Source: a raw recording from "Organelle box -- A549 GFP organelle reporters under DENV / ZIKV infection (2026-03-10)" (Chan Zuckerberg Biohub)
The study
Live A549 human lung adenocarcinoma cells, each well carrying one GFP-tagged organelle marker, are imaged in 3D every 6 h on a spinning-disk confocal, in two uninfected replicate wells, a Dengue-infected well and a Zika-infected well. With this marker there are 32 uninfected, 8 Dengue and 16 Zika fields; fields of one well may overlap and are not independent replicates.

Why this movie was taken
It is one uninfected control field (well B1) for comparison with infected fields; it was not chosen for what it shows. Left: GFP-tagged NPM1, a nucleolus marker, as a maximum projection that may not span the cells' whole depth; gamma 0.7, fixed contrast, brightest parts can saturate. Right: one plane of label-free phase reconstructed from brightfield, same field. 0.353 µm per pixel. Only four frames, at 0, 6, 12 and 18 h after the first; filming began a few hours after virus was added to the infected wells. Cells can move, divide or detach unseen between frames. No added correction for bleaching, drift or focus.

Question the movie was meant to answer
Without virus, what do NPM1-GFP distribution and brightness, cell shape and cell number look like over 18 h, and do they change?

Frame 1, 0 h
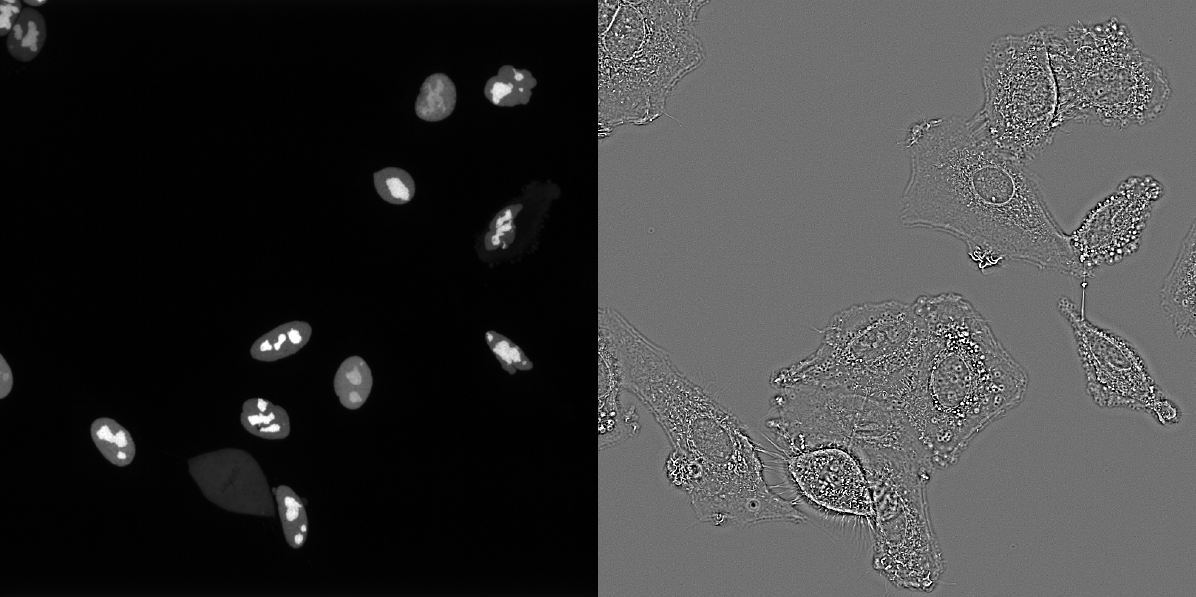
These A549 cells carry GFP on NPM1, an abundant nucleolar protein. In other work, NPM1 pentamers bind rRNA and arginine-rich proteins, helping condense the nucleolus's outer granular component, where ribosomal subunits are assembled (PMC4786410). NPM1 exchanges with the nucleoplasm, so its distribution can report ribosome-production state, stress and cell-cycle stage. This uninfected field shows how much these features vary without virus.

The sparse cells are mostly spread and attached, some in small contacting groups. Most are in interphase: NPM1 fills one to several irregular nucleoli, about four to six times brighter than the nucleoplasmic pool. Two nuclei have only about twofold contrast, but they differ. The upper one has a diffuse nucleolus and mottled NPM1 throughout, which could be late G2 or prophase, when NPM1 moves out between the condensing chromosomes (PMC3347620). The lower one keeps defined nucleoli in a smooth, unusually bright nucleoplasm, so its NPM1 is probably retained less well in the nucleolus rather than being scarce.

One cell in the lower group is in mitosis. It has rounded up but stays anchored by retraction fibres, and NPM1 is spread through the whole cell with no nucleoli, as expected once the nucleolus and nuclear envelope disassemble. A thin dark cleft at its centre is probably the metaphase plate seen edge-on, excluding much of the NPM1.

A narrow cell on the right is rimmed by surface blebs that fill with its faint cytoplasmic NPM1, and its small, lobed nucleus keeps its nucleoli. It may have divided recently and still be importing NPM1; a beaded strand to the narrow cell below could be a midbody bridge or a retraction thread. Because that neighbour lacks cytoplasmic signal, stress or a leaky nuclear envelope remains possible.

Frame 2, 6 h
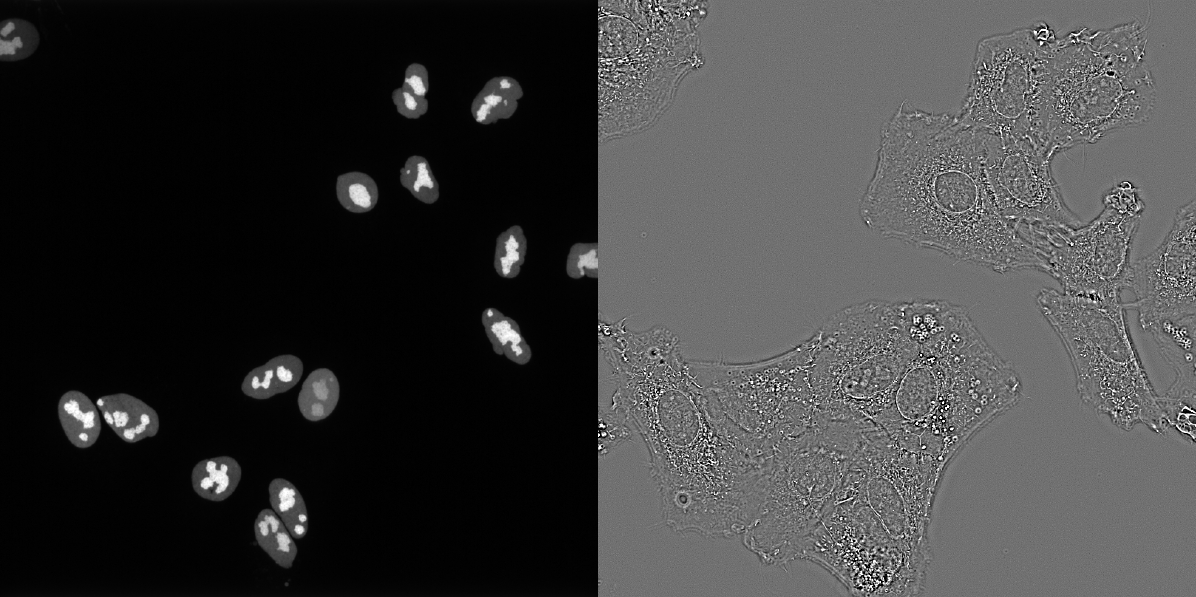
The mitotic cell has probably divided and its daughters have rebuilt their nucleoli. Its diffuse NPM1 is gone, and the lower group has seven nuclei instead of six. The likely daughters lie on opposite sides of the mother's position, about 67 µm apart and roughly perpendicular to the dark cleft, which supports the metaphase-plate reading. The nucleus now nearest the mother's position is probably a neighbour that moved in, because it keeps that neighbour's dark vacuole and very high contrast. The daughters' several separate nucleoli fit G1, when rRNA transcription resumes at multiple rDNA clusters and NPM1 returns; one nucleus is already large, so the pairing is provisional.

The two low-contrast nuclei diverged. The smooth one persists with the same nucleolar pattern, arguing against a brief cell-cycle transition and for a stable difference in how NPM1 divides between nucleolus and nucleoplasm. The mottled upper one is replaced by two high-contrast nuclei, probably daughters of a cell that was entering mitosis, although migration from elsewhere is possible.

The blebbing cell has spread, lost its cytoplasmic signal and kept its nucleoli, while its nucleus grew by about a fifth. This fits a young G1 cell finishing NPM1 import, though recovery from a brief stress could look the same. The narrow cell below it also spread and its nucleus grew by about half. Neighbours spread into broader contacts, as expected of healthy, growing cells.

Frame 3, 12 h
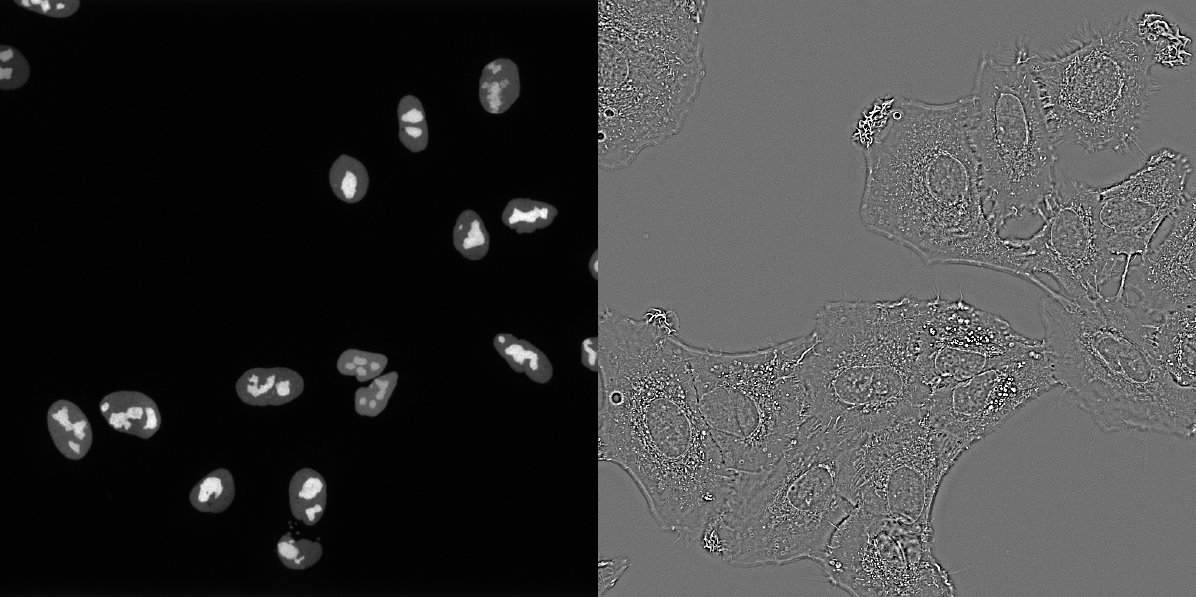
The persistent low-contrast cell in the lower group has probably divided. Two adjoining nuclei now occupy its place, each with several small nucleoli like early-G1 daughters, and the group rises from seven nuclei to eight. Both keep about twofold nucleolar-to-nucleoplasmic contrast, so the trait seems to be inherited. Their nucleoplasm is roughly 40% brighter than their neighbours' and their nucleoli clearly dimmer, so a simple shortage of tagged NPM1 does not explain it. That favours a lineage difference in nucleolar retention, and shows it does not prevent division.

The uppermost right-hand nucleus has changed the other way, its contrast falling from about 4.6 to 2.7. Its compact nucleoli have become dimmer and ragged-edged in a rounder nucleus while the cell stays spread. NPM1 is probably leaving the nucleolus as it disassembles before mitosis, though reduced rRNA synthesis could look similar.

At the lower edge, one granular cell has a notched nucleus, and small NPM1 specks lie between it and the neighbouring nucleus. Similar faint specks were already present near these cells earlier, so they need not come from the notched nucleus. They could be micronuclei, nucleolus-derived foci, which in other work carry NPM1 in the cytoplasm from anaphase into G1 (PMC3347620), or engulfed debris. Elsewhere, a branched nucleolus has become compact, consistent with liquid-like coalescence, and the two cell groups now touch through spreading and migration.

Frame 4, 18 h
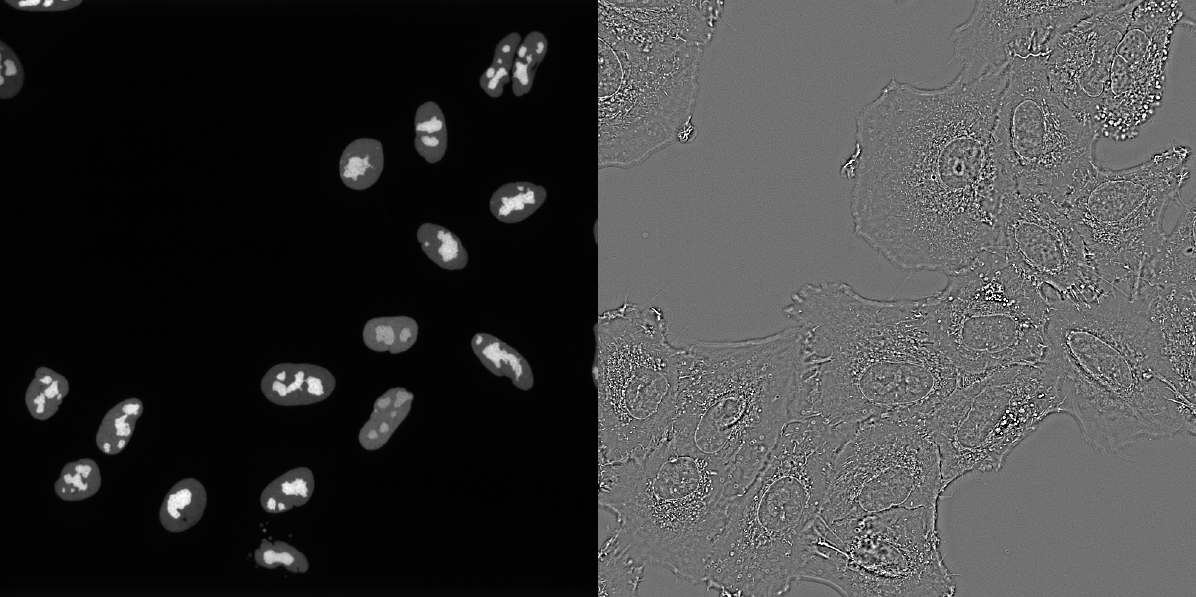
Division continues, and the uppermost right-hand cell bears out the pre-mitotic reading. Its ragged, dim nucleolus has given way to two slender side-by-side nuclei with several bright nucleoli each, so its daughters have probably rebuilt nucleoli within 6 h. The free edge of one is studded with blebs, as if it is still respreading, but no NPM1 remains detectable in its cytoplasm. On the left of the lower group, two nuclei have become three. The outer cell probably divided, taking the group from eight to nine.

The low-contrast daughters have moved apart, from about 12 to 30 µm between nuclei, and their nuclei have grown. They still share about twofold NPM1 contrast, strengthening the lineage explanation. In one, four nucleoli have become one large and one smaller body, probably by fusion, which takes hours to complete in human cells (PMC6879204); its sister keeps several.

The notched cell remains attached, with its nucleolus bright and NPM1 specks now scattered around its nucleus. That argues against rapid nuclear breakup, but without a DNA marker the specks could be micronuclei, NPM1 granules or debris. The nucleolus of the broadly spread upper cell is now dimmer and spiky, possibly approaching mitosis.

Over 18 h, this field shows growth and cell-cycle-linked NPM1 changes, without general nucleolar loss.

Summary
NPM1 cycles with the nucleolus. In interphase it concentrates where ribosomal subunits assemble, in exchange with a nucleoplasmic pool. In other work, it leaves the nucleolus in prophase, disperses at mitosis (PMC3347620) and returns to nucleoli as rRNA transcription resumes.

At 0 h most cells were in interphase and one was rounded in mitosis, with diffuse NPM1. By 6 h that cell had probably divided, and every nucleus in view had nucleoli. The mottled upper low-contrast cell had probably divided too, and a blebbing cell, perhaps a recent daughter, had spread and lost its faint cytoplasmic NPM1. By 12 h the persistent low-contrast cell had probably divided into two similar nuclei, while the uppermost right-hand cell's nucleoli became dim and ragged. By 18 h two nuclei replaced that one, and another division probably occurred at the left.

The inner nuclei, excluding those at the field edges, rose from 11 (counting the mitotic cell once) to 13, 14 and 16. Five divisions without loss would account for this, but no division was caught completing and lineages are inferred. Cells also spread and joined their neighbours.

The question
Partly. All four frames show that, without virus, most interphase cells keep NPM1 nucleoli about three to seven times brighter than the nucleoplasm. There is no field-wide loss or redistribution. Typical nucleoplasmic and nucleolar signals fall by roughly 13% over 18 h, and two of three other uninfected fields also dim, so a modest drop is not a sign of infection. Bleaching, nuclear growth and saturation at 0 h prevent a firmer measurement. Individual cells do change: NPM1 is diffuse in mitosis (0 h), faintly cytoplasmic in one cell (0 h), nucleoli can be dim or ragged (0, 12 and 18 h), and their number and shape vary.

Cells spread into broader contacts by 6 h and the two groups join by 12 h. Inner nuclei increase about 45% by 18 h. Low-contrast nuclei and cells with cytoplasmic NPM1 recur in the other uninfected fields checked, so neither marks infection by itself. One field cannot define the uninfected range or show how infection differs; all replicate uninfected fields and matched infected ones are needed.

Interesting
1. Inherited low contrast (0–18 h). The low-contrast cell's probable daughters share its roughly twofold NPM1 contrast. Their nucleoplasm is brighter than their neighbours' while their nucleoli are dimmer, pointing to weaker nucleolar retention rather than low expression alone; a different tag-to-native NPM1 ratio is also possible. Similar nuclei appear in three other uninfected fields. Persistence is clear, inheritance fairly likely and cause unknown. Minute-scale tracking, unsaturated total GFP, antibody staining for total NPM1 and FRAP would test it.

2. Dimming before division. Two nuclei with dim, ragged or mottled NPM1, at 0 and 12 h, were apparently replaced by pairs within 6 h, and another uninfected field shows the same for a nucleus with scattered NPM1. NPM1 may leave nucleoli in late G2 or prophase. Confidence is moderate: texture seems more telling than low contrast, because the smooth low-contrast cell did not divide by 6 h. The spiky upper nucleolus at 18 h is an untested prediction. Imaging every few minutes with a FUCCI reporter would decide.

3. NPM1 specks outside a nucleus (mainly 12–18 h). Several specks lie around the notched cell, possibly a daughter of the 0 h mitotic cell. Fainter ones were already nearby at 6 h and beside the neighbouring nucleus at 0 h, so their cell of origin is unclear. They could be micronuclei, nucleolus-derived NPM1 foci left from mitosis or engulfed debris. Their presence is clear, their identity uncertain. DNA, lamin and lysosome staining would separate these.

